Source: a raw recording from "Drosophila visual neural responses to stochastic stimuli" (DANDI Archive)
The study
The authors image neurons of the motion-detection circuit in the optic lobe of living Drosophila by two-photon microscopy during visual stimulation. They alter ion channel expression in single cell types to ask how the timing of excitatory and inhibitory inputs bears on the speed tuning of motion detection. T4 cells (light edges) receive excitation from Mi1 and Tm3 and inhibition from Mi4 and CT1.

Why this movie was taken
It is one of many recordings collected to measure visual responses of individual cell types with normal or altered channels; the clip was not chosen for its content. A female fly overexpresses the potassium channel slowpoke in Mi1, a medulla input to T4. Mi1 carries GCaMP6f (brighter as calcium rises; 930 nm excitation). One grey fluorescence panel; no structures are labelled. 195 frames, 0 to 59.69 s from clip start, about 0.31 s apart, each averaging 4 raw frames (7585-8364 of 10105), so faster changes are blurred. Times assume 13 Hz; a series header says 3 Hz. Scale and stimulus times are not stored. Frames appear already motion-corrected (black margins and jumps possible), with 1 px smoothing and fixed contrast; bleaching is uncorrected. Horizontal stripes or uniform flicker are probably stray stimulus light. Orientation may be rotated or mirrored.

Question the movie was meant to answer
How does calcium in Mi1 neurons with slowpoke overexpression vary over time and place during a visual-stimulus session?

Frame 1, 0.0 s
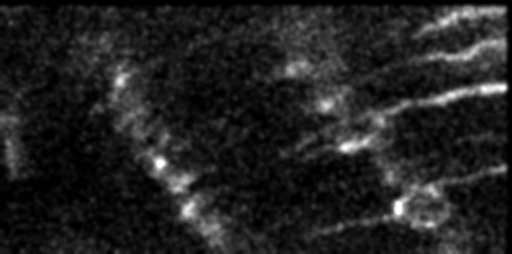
Mi1 neurons carry light-increment signals through the fly's medulla, roughly one cell per column. Each sends a neurite inward from a cell body in the outer cortex and arborizes in layers M1, M5 and M9/10. From other work, L1 is a major input: its glutamate inhibits Mi1, so brightening, which reduces L1 release, depolarizes Mi1. Mi1 then opens presynaptic calcium channels and excites T4 with acetylcholine. Slowpoke is a BK potassium channel opened by voltage and calcium together. Extra channels would probably repolarize Mi1 sooner and shorten or shrink its calcium signals, which could alter T4's speed tuning, although GCaMP6f blunts fast kinetics.

Here several Mi1 neurites run side by side into a patchy arbor zone, and a second, beaded band of terminals crosses their path deeper along it. A faint third strip lies beyond. These are plausibly M1, M5 and M9/10 in order, but the layers are unlabelled. One cell forms a ring with a bright spot on its rim, either processes encircling a column or a cell body with a dim nucleus.

GCaMP6f is brightest in neurites and a few varicosities. One frame cannot separate high calcium from dense indicator, so this is a baseline, not evidence of a response.

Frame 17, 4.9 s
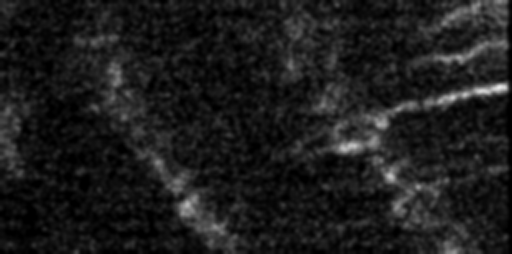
Mi1 terminals in the deeper band, plausibly M5, lose much of their GCaMP6f signal at the end of this interval. Terminals at one end of the band brighten by 4.0 s, then most of the band falls by about 40% between 4.3 and 4.9 s, as do two outer-arbor patches. Faint horizontal stripes, probably stray stimulus light, strengthen from 4.3 s, just as the fall begins. A change of visual stimulus that lowers Mi1's drive is therefore the leading explanation, and GCaMP6f can decay within a second. Darkening would restore L1's glutamatergic inhibition, but the stripes do not say which way the light changed.

A small change of focal depth may add to it. One neurite is brighter at 4.9 s than at 4.0 s while its neighbours fade, and thin fibres crossing between the layers at 3.4-4.0 s are gone. The ring and its adjoining neurites also faded together early on, partly returning at 3.7-4.0 s, before the stripes. No slowpoke effect can be claimed.

A second loop, beside the bright neurite at 2.5 and 4.9 s, makes column-encircling arbors likelier than a cell body for the first ring.

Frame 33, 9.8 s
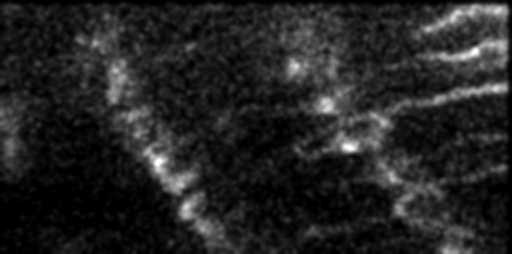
Mi1 neurons brighten together at the end of this interval, a calcium rise shared across columns and probably driven by the stimulus. The deeper terminal band stays dim from 4.9 to 8.9 s, apart from a small lift at 8.3 s, and faint stripes of probable stimulus light persist through that time. The stripes drop out at 9.2 s and the rise starts in the same frame: by 9.8 s the band's varicosities have doubled and several outer-arbor patches have tripled, with the two outermost neurites also much brighter and the tissue beside the band darker. Stray light would have lifted both. A rise within a second suits GCaMP6f, and a light increment over a large part of the visual field could relieve L1's inhibition of many Mi1 cells at once.

Focus is a weaker explanation. The image shifted from 8.0 s, over a second before the rise, and was settling back by 9.8 s, although thin fibres between the layers do reappear with the brightening. The change is also uneven: one outer-arbor patch beside the lower loop was brightest at 6.5-7.4 s, when the deeper band was dim, and does not join in now, while the third strip barely changes.

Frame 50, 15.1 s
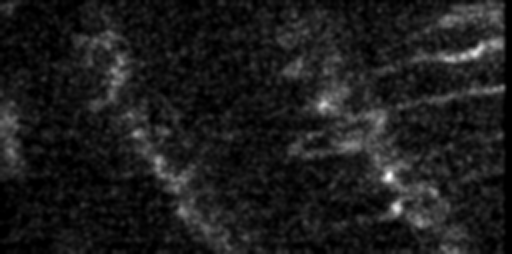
Mi1 terminals in the deeper band hold and slowly raise their GCaMP6f signal for more than four seconds, then lose much of it between 13.5 and 15.1 s. In other work Mi1 calcium responds to a five-second full-field flash with a peak that settles within two seconds to a sustained plateau (PMC6845231), so a step of light could keep Mi1 raised this long. Here the signal climbs instead of settling, apart from one dip at 10.2 s, which suggests a different or continuing stimulus, or calcium that accumulates slowly.

The ending is probably stimulus-driven, because faint stripes of probable stimulus light return from 14.2 s as the terminals fall, as they did at the first loss. Focus or cell-to-cell differences add to it: two neurites fade strongly, one of them thinning, while the neurite between them stays fairly bright until 14.8 s. Two varicosities beside the lower column-like loop remain bright or strengthen as the deeper band dims. A bead where one neurite enters the outer arbor appears by 11.7 s and is largely lost by 15.1 s.

From 11.7 s the first ring opens into processes running inward, which favours an arbor over a cell body.

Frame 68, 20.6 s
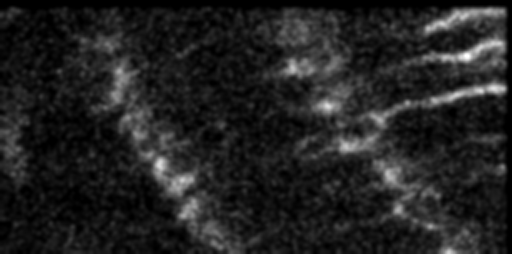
Mi1 neurons dim across most of both arbor layers and then brighten together again, repeating the pattern seen at 9.8 s. The deeper terminal band is weakest around 17.8-18.8 s, apart from brief flares at one end. The rise begins at 19.4 s, as the faint stripes of probable stimulus light weaken, and by 19.7-20.6 s the band's varicosities, the upper outer-arbor patches and three neighbouring neurites have all gained GCaMP6f signal. Ten seconds separate the two rises, and both come as the stripes go, so a repeating stimulus that raises Mi1 calcium is the best explanation. A rise lasting about a second is slow enough for the indicator to follow.

This brightening comes with an image shift, so tissue movement probably adds to it, perhaps itself evoked by the stimulus. The varicosities beside the lower loop do the reverse: they peak at 16.9-17.2 s, while most of the deeper band is dim, and stay weaker as it recovers. One neurite nearly disappears at 17.8 s, yet its neighbour persists. The brightened neurite can now be followed into a fork in the outer arbor, plausibly where Mi1 starts branching in M1.

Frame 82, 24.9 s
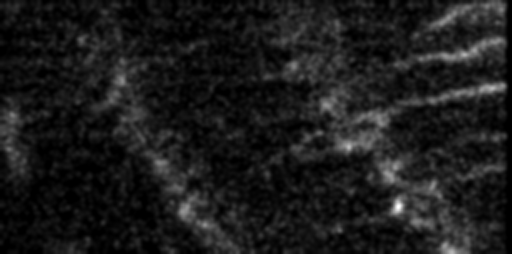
Mi1 neurons hold their raised GCaMP6f signal for about four seconds, then dim again between 24.3 and 24.9 s in the deeper terminal band, the upper outer-arbor patches and the three prominent neurites. Similar losses ended near 4.9 and 15.1 s, with recoveries near 9.8 and 19.7 s, so the signal alternates at ten-second intervals, about five seconds raised and five seconds low. Each loss so far begins as stripes of probable stimulus light return, here again at 24.3 s. A stimulus alternating every five seconds therefore probably sets the cycle; the third strip and the lower loop do not follow it, so neither overall detector gain nor laser power can explain it.

Some differences between cells remain. As most arbors dim, the varicosity on the lower loop brightens, much as the lower-loop varicosities did at the previous loss. Neighbouring neurites also separate: the forked one weakens at 22.2-22.8 s while the next is bright by 22.8 s, and at the loss it outlasts the terminals by about 0.3 s. Small movements of the tissue or different visual inputs could cause this. Without control flies, an effect of slowpoke cannot be isolated.

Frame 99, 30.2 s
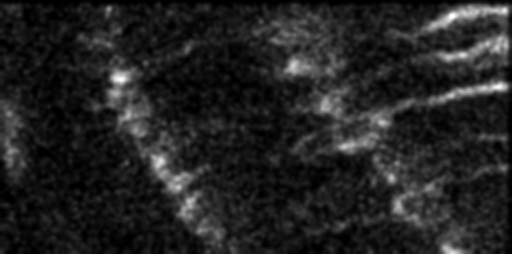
Mi1 neurons stay dim for about four seconds, then brighten together for a third time, keeping the ten-second rhythm of the recoveries near 9.8 and 19.7 s. The deeper terminal band is faint and diffuse through 28.9 s, for as long as the stripes of probable stimulus light last. At 29.2 s, as the stripes weaken, its varicosities and the uppermost neurites gain GCaMP6f signal, and by 30.2 s the band and the upper outer-arbor patches are much brighter. This regularity fits a repeating stimulus that depolarizes many Mi1 cells at once, with calcium building over about a second. The image shift is seen only from 30.2 s, after the rise has begun, so movement is not its main cause.

The lower-loop cells again do the opposite. Their paired varicosities peak at 26.2-26.5 s and the thin process running inward stays clear at 26.8-27.7 s, while the band is weak; the varicosities fade as it recovers. A column with an opposite light history could respond out of phase. Tissue tilting through focus could also do this, and the fibre crossing between layers does return at 30.2 s, but the repeated timing suggests that either cause is locked to the stimulus.

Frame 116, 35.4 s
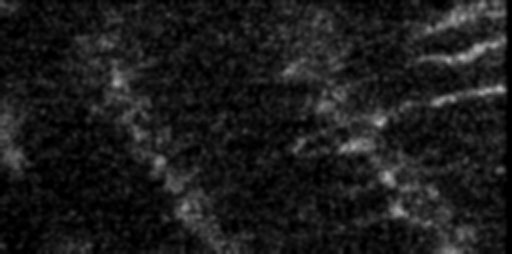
Mi1 neurons reach a late peak and then dim for the fourth time, keeping the ten-second rhythm. Within the raised phase the signal wavers: neurites, outer arbors and the deeper band all dip at 31.4-31.7 s. The three prominent neurites recover at 32.0 s, two of them nearly doubling or more, and the deeper varicosities are brightest at 32.3-33.2 s. Both compartments then stay high to 34.2 s apart from a one-frame dip at 33.5 s. Calcium that builds while the stimulus lasts would give such a late peak. Shared dips of a frame or two look more like brief movement than calcium, since most structures drop and return together.

The loss begins at 34.5 s and deepens from 34.8 s, when stripes of probable stimulus light return; the band falls to about half its level by 35.4 s. That is quick enough for GCaMP6f clearance. The forked neurite also dims and breaks up just before its fork, while a bead at the fork persists, suggesting some tissue movement. The paired varicosities beside the lower loop brighten at 34.8 s as the band falls, again out of phase. Any faster repolarization by slowpoke cannot be judged without control cells.

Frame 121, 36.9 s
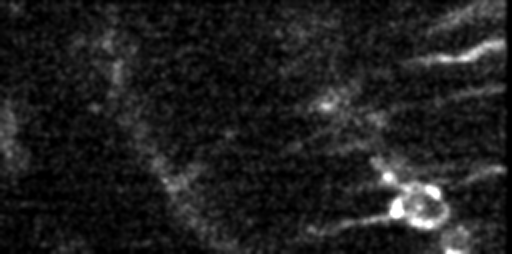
One Mi1 arbor, the lower loop, brightens abruptly while the deeper terminal band stays weak. A rim varicosity strengthens at 35.7 s; by 36.0 s the ring, the process running inward from it and the outer neurite leading into it have all roughly doubled or more, with the adjoining pair of varicosities following by 36.3 s. A calcium rise confined to one cell would light its connected parts together like this, and GCaMP6f is much brighter here than in neighbouring arbors. Local light drive in one column is a possible cause; a cell firing out of turn, without visual drive, is another.

Movement is an unlikely cause of the rise, because the image stays in register and the ring keeps its outline, but it may explain the brief weakening of the ring at 36.6 s. The forked neurite dips and recovers separately, strongest at 36.3 s and faint at 36.0 and 36.9 s. The rise falls in the band's dim phase, as smaller ones did near 17 and 26 s. The inward process is lost before the deeper band, so whether its terminals share the rise cannot be judged. The closed ring with processes on both sides supports an arbor encircling a column.

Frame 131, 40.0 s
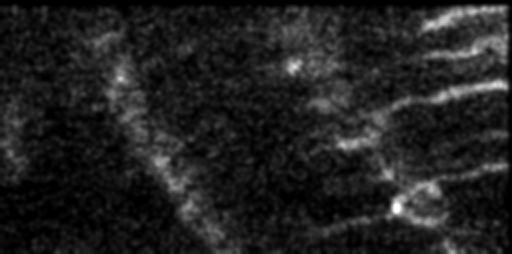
Mi1 neurons brighten together for the fourth time at the end of this interval, keeping the ten-second rhythm, while the lower-loop arbor begins to give up its signal. The deeper terminal band and the upper neurites are weakest around 39.1 s. The rise starts at 39.4-39.7 s, as the stripes of probable stimulus light fade; by 40.0 s the band and three neurites have recovered, and the forked one can be followed into a bright inner branch of the outer arbor.

The loop stays bright for over three seconds, so its rise was not a brief transient; sustained local drive could maintain it. Its adjoining varicosities peak at 37.5-37.8 s and fade by 39.4 s, before the rim does, so they may belong to another cell or lie at another depth. The ring weakens from 39.1 s and the rim bead from 39.7 s, together with the inward process; by 40.0 s the ring has lost nearly half its signal. The ring's decline starts before the image shifts at 39.7 s, which suits calcium clearance in one cell as its drive ends.

At 39.4 s the outer neurite meets the loop's rim, opposite the inward process, suggesting one Mi1 cell continuing through its column.

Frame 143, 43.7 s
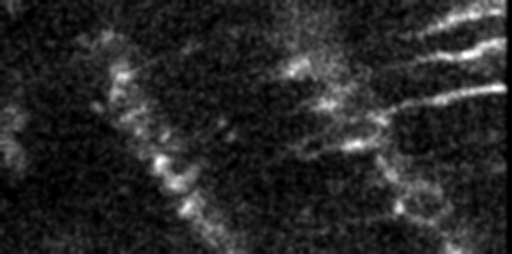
Mi1 neurons hold their shared raised GCaMP6f signal for nearly four seconds, as in earlier cycles, while the lower-loop arbor loses the rest of its own. The deeper terminals build gradually: by 42.5 s distinct varicosities stand out, and they remain bright at 43.7 s. Sustained or repeated visual drive could keep presynaptic calcium raised this long, and the slow build recurs in each raised phase, as it does in other Mi1 recordings of this dataset, including a fly without slowpoke overexpression. Sharper beads and a clearer fibre entering the band suggest that better focus adds a little.

The loop's rim bead holds an intermediate level until 40.9 s and then drops by about a third by 41.5 s, so the loop empties in two steps, with the ring itself already low. The overlap with the band's recovery shows that the two are not strictly opposite. The outer neurite joining the loop nearly vanishes at 41.2 s, in step with the rim, as expected if they are one cell whose calcium clears, although movement through focus could look the same.

The forked cell gains a bead at its branch point by 41.2 s, while its inner branch persists, plausibly a varicosity of the M1 arbor.

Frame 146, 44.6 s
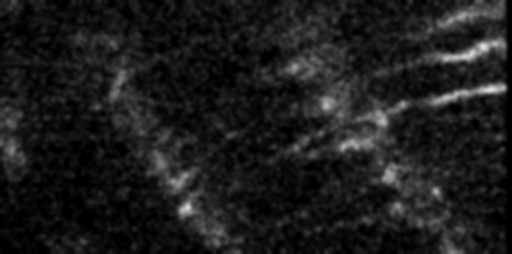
Mi1 neurons enter a fifth shared dimming on the ten-second rhythm, and this time the loss is abrupt. Deeper-band varicosities stay bright through 44.3 s, then the band loses about 40% of its signal by 44.6 s, along with two outer-arbor patches. The forked neurite and the one above it keep most of their GCaMP6f signal. Calcium falling first at terminals, as presynaptic channels close at the expected change of stimulus, could produce that contrast. So large a drop in about 0.3 s is near the limit of GCaMP6f clearance, so a small movement may have sharpened it.

Changes in the cells' outlines agree with some movement through focus. The fibre entering the uppermost varicosity is lost by 44.3 s, before that varicosity dims, and a thin oblique process remains in its place. One varicosity farther along the band stays bright. Meanwhile the forked cell's inward branches become clearer past the fork, the third strip persists and the lower loop breaks into separate beads. Calcium decline and movement probably coincide, so this speed cannot be credited to slowpoke.

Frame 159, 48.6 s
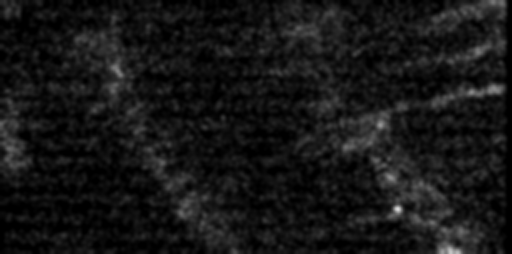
Two Mi1 varicosities where the lower loop meets the outer arbor flare early in the shared dim phase. They become far brighter than their neighbours by 45.2 s, stay bright to 46.2 s and lose much of that signal by 46.8 s. A brief calcium rise suits this course, since GCaMP6f can clear within about a second. The same pair also rose near 17, 26 and 36-38 s, each time while the deeper band was dim and stripes of probable stimulus light were present. This cell or its column therefore probably prefers the opposite half of the stimulus cycle, perhaps because it sees a different part of the display.

Movement remains a contributor. The forked neurite weakens during the flare, while the one above stays bright until 46.2 s and then nearly disappears at 46.8 s as the forked one returns. Both strengthen briefly at 47.4 s before fading. The deeper band stays mostly dim, without its shared recovery, while the bead on the loop's inward process persists and another varicosity beyond the loop brightens by 48.0 s. This staggered sequence suggests small shifts of the focal plane on top of local activity.

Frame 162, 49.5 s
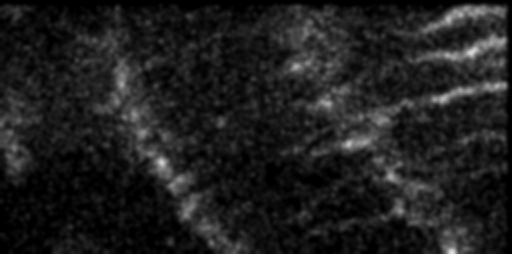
Mi1 neurons brighten together for the fifth time, on schedule with the ten-second rhythm, and the neurites lead. The two uppermost neurites more than double by 48.9 s. The deeper terminals build from 48.9 to 49.5 s, with distinct varicosities by the end, when the upper outer-arbor patches and the forked cell's inner branch also strengthen. Stripes of probable stimulus light are strongest at 48.6 s and vanish at 48.9 s, in the same frame as the first rise. The same conjunction accompanied the earlier recoveries, so a stimulus change is very probably what raises Mi1 calcium. The stripes do not show whether the screen became brighter, darker or started to move. Electrical spread along so short a neurite should take milliseconds, so a lag of 0.3-0.6 s at the terminals is more likely slow calcium build-up or changing focus.

Focus contributes to the detail: the forked neurite dips at 49.2 s while the one above stays bright, the loop is sharpest at 48.9 s and then blurs, and a faint additional neurite appears by 49.5 s. The bead on the loop's inward process fades even as that process becomes traceable farther inward.

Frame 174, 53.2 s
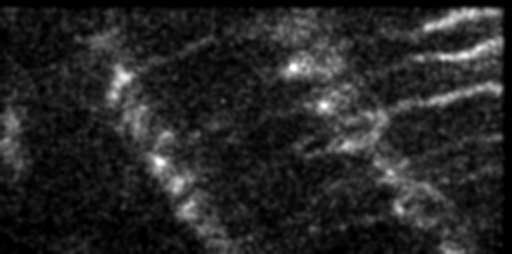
Mi1 neurons hold their shared raised GCaMP6f signal for nearly four seconds, as in earlier cycles, with one shared wobble near the start. The three prominent neurites dip at 50.2 s, peak together at 51.4 s and settle slightly lower; the deeper band dips and peaks with them, then is bright again at 52.9-53.2 s. Two upper outer-arbor beads build more gradually and are strongest at 53.2 s. Sustained visual drive, with calcium accumulating at presynaptic sites, could explain that late gain; a plateau this long gives no measure of how quickly slowpoke repolarizes the cell.

The early dip is probably movement: neurites and arbors weaken together for one frame, one neurite blurs and broadens while a fainter neighbour farther down brightens. Focus may also help the late gain, since the fibre entering the uppermost varicosity is clear at 52.0 s, lost at 52.6 s and clear again at 53.2 s.

The lower loop re-forms faintly as a ring by 53.2 s, and its paired varicosities are bright at 51.4-51.7 s while the band is raised, so the opposite phase of that region is a preference, not a rule.

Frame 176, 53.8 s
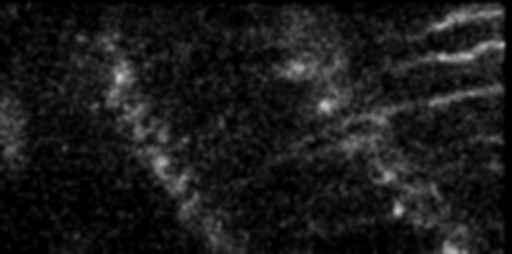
Mi1 neurons dip together at the end of this interval, near the time of the next expected loss but slightly ahead of it. Deeper-band varicosities and the two upper outer-arbor beads lose GCaMP6f signal in steps at 53.5 and 53.8 s, while the three prominent neurites dim mainly in the second step. Earlier losses developed about half a second after the stimulus changed, and by that ten-second timetable the change is not due until about 54.1 s; stripes of probable stimulus light are not yet clearly back. Calcium clearance could follow this course, but the timing makes a brief movement the likelier cause, and the order of terminals and neurites, one frame apart, says nothing secure about slowpoke.

The outlines agree. The image slides back during both steps, the fibre entering the uppermost varicosity disappears, and the forked neurite gains a gap before its fork even as its inner branches become traceable farther inward. The lower loop's ring breaks up, yet its rim bead stays visible and an arbor beyond it brightens. Its inward process sharpens at 53.5 s, then fades.

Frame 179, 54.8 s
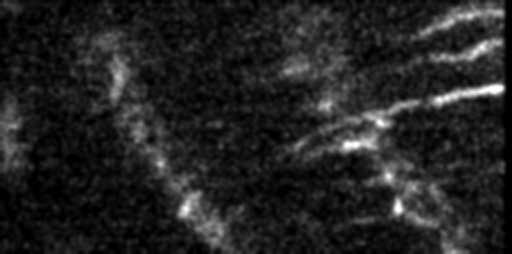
Most Mi1 cells regain signal after their dip, and then one of them, the forked cell, brightens well above its earlier level. At 54.2 s the deeper band, the outer-arbor beads and all three neurites lift together, as after a brief movement. Between 54.2 and 54.5 s the forked neurite, its branch-point bead and its inner branches gain a further 50-75% and hold it at 54.8 s, while the two neurites above change little. A calcium rise confined to one cell would light connected parts together like this. Stripes of probable stimulus light are strong at 54.5 s, so the rise comes as the stimulus changes, perhaps as its column receives its own light drive. The deeper band's lowest varicosities also brighten and could include its terminal, though the connection cannot be traced.

Focus still matters: the gap before the fork closes at 54.5 s and reopens at 54.8 s without the outer neurite dimming. The lower loop's rim bead and inward process strengthen mainly at 54.8 s, so its column either responds later or enters focus separately. The rest of the deeper band remains at an intermediate level, so the shared loss that usually follows the stripes is not yet complete.

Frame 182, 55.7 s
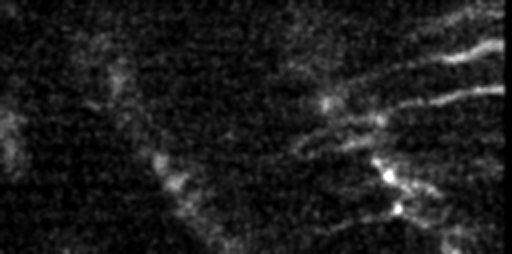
Mi1 neurons complete their sixth shared dimming, while two varicosities where the lower loop meets the outer arbor flare again. The deeper band and upper outer-arbor beads fall through 55.1 s and are low by 55.7 s, about a second after stripes of probable stimulus light returned. The forked neurite, branch-point bead and inner branches weaken at 55.1 s, partly recover at 55.4 s and weaken again, so that cell's rise peaked for under a second, a course GCaMP6f could follow. The paired varicosities become bright at 55.4 s and hold at 55.7 s, about ten seconds after their flare near 45.2 s. Their recurrence in the dim phase supports a response locked to the opposite half of the stimulus cycle.

Focus is shifting as well. The uppermost neurite blurs and spreads while the one below it brightens, and the forked cell's branches change outline as well as intensity. The loop's rim bead stays bright, and its inward process can be followed farther by 55.4-55.7 s. Most of the deeper band stays dim, with signal concentrated in two middle varicosities, so movement probably modifies which cells show a change that the stimulus sets.

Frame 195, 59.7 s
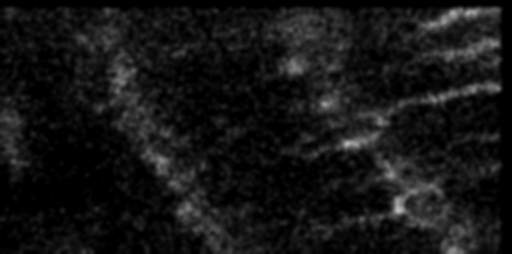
Mi1 varicosities where the lower loop meets the outer arbor flare a second time in this dim phase, and a sixth shared recovery has barely begun as the recording ends. The first flare lasts to 56.0 s and fades by 56.9 s; the pair becomes very bright again at 57.8-58.2 s, brighter than at any earlier time, and loses most of its GCaMP6f signal by 59.1 s. The ring, its rim bead and its inward process rise with the pair at 58.2 s, so neighbouring arbors in this region share the event. Repeated calcium rises of about a second would fit. A faint outer neurite leading toward them appears at 57.8-58.5 s, perhaps their own cell's input process, lit by calcium or brought into focus.

Movement also contributes: the neurite above the forked one dims as the forked one brightens at 57.8 s, and the image shifts at 58.8-59.1 s. Stripes of probable stimulus light fade by 58.8 s. One upper outer-arbor bead then gains signal and the forked cell flickers brighter at 59.4 s, but the deeper band stays near its dim level. The stimulus half-cycle that usually raises Mi1 has just started, so the clip ends before a full response could develop.

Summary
Mi1 neurons carry light-increment signals from outer to inner medulla and excite T4. From other work, brightening relieves L1's glutamatergic inhibition, Mi1 depolarizes and calcium enters its presynaptic sites; in wild-type brains Mi1 calcium peaks and then holds a plateau through a five-second flash (PMC6845231). Slowpoke, a BK channel, would probably repolarize Mi1 sooner.

Here several Mi1 cells send parallel neurites into an outer arbor zone, plausibly M1. A deeper varicose band, plausibly M5, and a faint third strip lie beyond. GCaMP6f signal in the band, upper outer arbors and several neurites alternates with a ten-second period, about five seconds raised and five low. Losses pass halfway near 4.6, 14.8, 24.6, 35.0, 44.6 and 55.0 s. Recoveries come near 9.4, 19.7, 29.7, 39.8 and 49.5 s, and one is just starting at the end. Faint stripes, probably stray stimulus light, alternate on the same clock: each loss follows their return at about 4, 14, 24, 34, 44 and 54 s, and each recovery follows their disappearance. Arbors around the lower loop often brighten in the opposite half, most strongly the ring cell at 36-40 s. The forked cell brightens separately at 54.5 s.

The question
The movie answers where and when Mi1 calcium probably varies, but not what slowpoke does to it. The main variation is a shared response locked to an alternating stimulus: the band averages about 1.5 times and the upper outer arbor about 1.9 times as bright in the raised half. Compare the dim band at 24.9 s with its bright varicosities at 53.2 s. Movement through focus is secondary. Arbors keep nearly the same outlines in both halves, other recordings of the dataset, including two from other flies, show the same cycle, and the lower loop and third strip do not follow it. Image shifts accompany several recoveries and may explain brief dips near 31.5, 50.2 and 53.8 s. The stripes do not reveal what the screen showed, and in one fly of another genotype the signal was higher with stripes, so light polarity is unknown. Without control flies, slowpoke's effect cannot be identified.

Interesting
1. The paired varicosities beside the lower loop peak higher in all six stripe-present halves than in the adjacent ones, opposite to their neighbours. Their column could see another part of the display, or tilted tissue could bring it into focus as the band leaves. The recurrence is fairly secure, the cause is not. Volumetric imaging with a calcium-insensitive red marker and receptive-field mapping would separate these.

2. Within each raised half the signal climbs over seconds instead of peaking early and settling, as in wild-type flash responses elsewhere. This need not be slowpoke: a fly with a glutamate-receptor knockdown and no slowpoke overexpression climbs as well, so an ongoing stimulus may be the reason. Confidence is moderate for the climb and low for any cause. The same known stimulus in control and slowpoke flies would test it.

3. One Mi1 arbor forms a ring joined to an outer neurite and an inward process; all parts rose two- to threefold together at 36 s and stayed bright for over three seconds, with the image in register at the onset. I am moderately confident that this is one cell's calcium, and that the ring is an arbor around a column's core. Sparse labelling with a column marker, or connectome reconstructions, could check the shape.

